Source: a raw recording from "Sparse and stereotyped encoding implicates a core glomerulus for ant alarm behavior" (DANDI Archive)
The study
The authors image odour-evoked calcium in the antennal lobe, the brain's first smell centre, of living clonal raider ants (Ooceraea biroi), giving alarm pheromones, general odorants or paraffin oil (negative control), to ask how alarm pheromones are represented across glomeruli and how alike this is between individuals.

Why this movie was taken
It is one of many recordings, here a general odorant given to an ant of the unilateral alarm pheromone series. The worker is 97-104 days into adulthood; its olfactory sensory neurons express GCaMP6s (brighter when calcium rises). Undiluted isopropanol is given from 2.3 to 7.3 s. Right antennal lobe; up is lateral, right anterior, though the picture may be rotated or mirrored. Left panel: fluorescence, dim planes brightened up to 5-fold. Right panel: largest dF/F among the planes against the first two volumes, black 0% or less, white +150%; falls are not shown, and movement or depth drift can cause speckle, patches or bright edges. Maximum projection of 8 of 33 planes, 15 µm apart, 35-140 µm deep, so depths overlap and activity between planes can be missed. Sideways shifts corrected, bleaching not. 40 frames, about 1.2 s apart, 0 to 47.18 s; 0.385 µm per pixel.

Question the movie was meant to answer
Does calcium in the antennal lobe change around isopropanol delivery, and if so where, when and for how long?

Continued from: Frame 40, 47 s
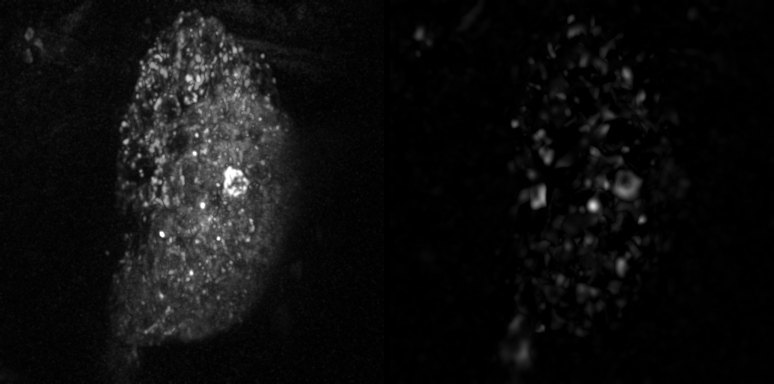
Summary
Antennal sensory neurons carrying the same odorant receptor generally converge on one glomerulus. GCaMP6s in their terminals therefore reports odour input to the lobe. The input was quiet until about 2 s. After isopropanol delivery began at 2.3 s, faint rises at about 4 s became a few compact patches of about +100 to +135% by 5-6 s: posterior margin, posterior-lateral edge, lateral tip, medial half and anterior-medial region. Most of the lobe showed little rise, as expected if only some receptors detect isopropanol. The resting anatomy stayed aligned while the patches grew, and most sites held until about 10 s, almost 3 s after the valve closed.

From 11-12 s, repeated brain shifts were added to a slow decay. Sites faded and returned together as the anterior resting clump opened and closed, notably at 13, 15, 18 and 22 s. Larger displacements at 31, 35 and 46-47 s scattered apparent rises across the lobe. Between volumes with similar anatomy, the posterior-lateral site fell to half its peak by about 21 s and the lateral tip by about 25 s, and both were near baseline by 41-45 s. The posterior margin fell to half by about 29 s and then stayed near +60%.

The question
The movie largely answers it. Calcium rose in the sensory terminals of a small set of separated sites, beginning about 4 s, clear by 5-6 s and mostly held to 10 s. Movement is unlikely to explain the onset, because anatomy outside the sites matched the baseline as well as baseline volumes matched each other. Input then declined over tens of seconds, at different rates. Single drops at 15, 19, 31, 35 and 47 s reflect displacement and cannot be read as decay. Duration stays unresolved at the posterior margin, the more medial site and the central spot, which remained raised to 41-45 s, when slow drift was also present. In another ant's isopropanol recording, one strong site near the lateral tip also rose by 5 s and decayed slowly, to half by about 18 s and near baseline by 44 s. Overlapping depths prevent counting glomeruli, and one trial without its paraffin oil control cannot prove odour specificity.

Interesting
1. The posterior-margin signal outlasts odour delivery by up to about 40 s. It could mean prolonged receptor firing, retained odour or slow calcium clearance. Confidence is moderate to 30 s, when the anatomy still matched baseline, and low after that, because slow drift could mimic it. Repeated pulses, a paraffin oil control, measured odour clearance and three-dimensional registration against a calcium-insensitive marker would test this.

2. Brain movement becomes conspicuous after isopropanol, with repeated displacements from 11-12 s. Odour might arouse the ant and trigger muscle or gut movement, or the movement might be spontaneous. Displacement is well supported, but a link to odour is a guess: in another ant's isopropanol recording, shifts were already present before the odour. Longer baselines, paraffin oil trials and simultaneous video of the antennae, mouthparts and body could separate these.

3. Sharp resting granules and a ring-forming anterior clump stand out in this old worker. They could be aggregated indicator, age-related autofluorescent material or dense axon endings. Their presence is clear, their identity unknown. Young and old ants with and without GCaMP6s could be compared by emission spectrum, then by antibody staining or electron microscopy.

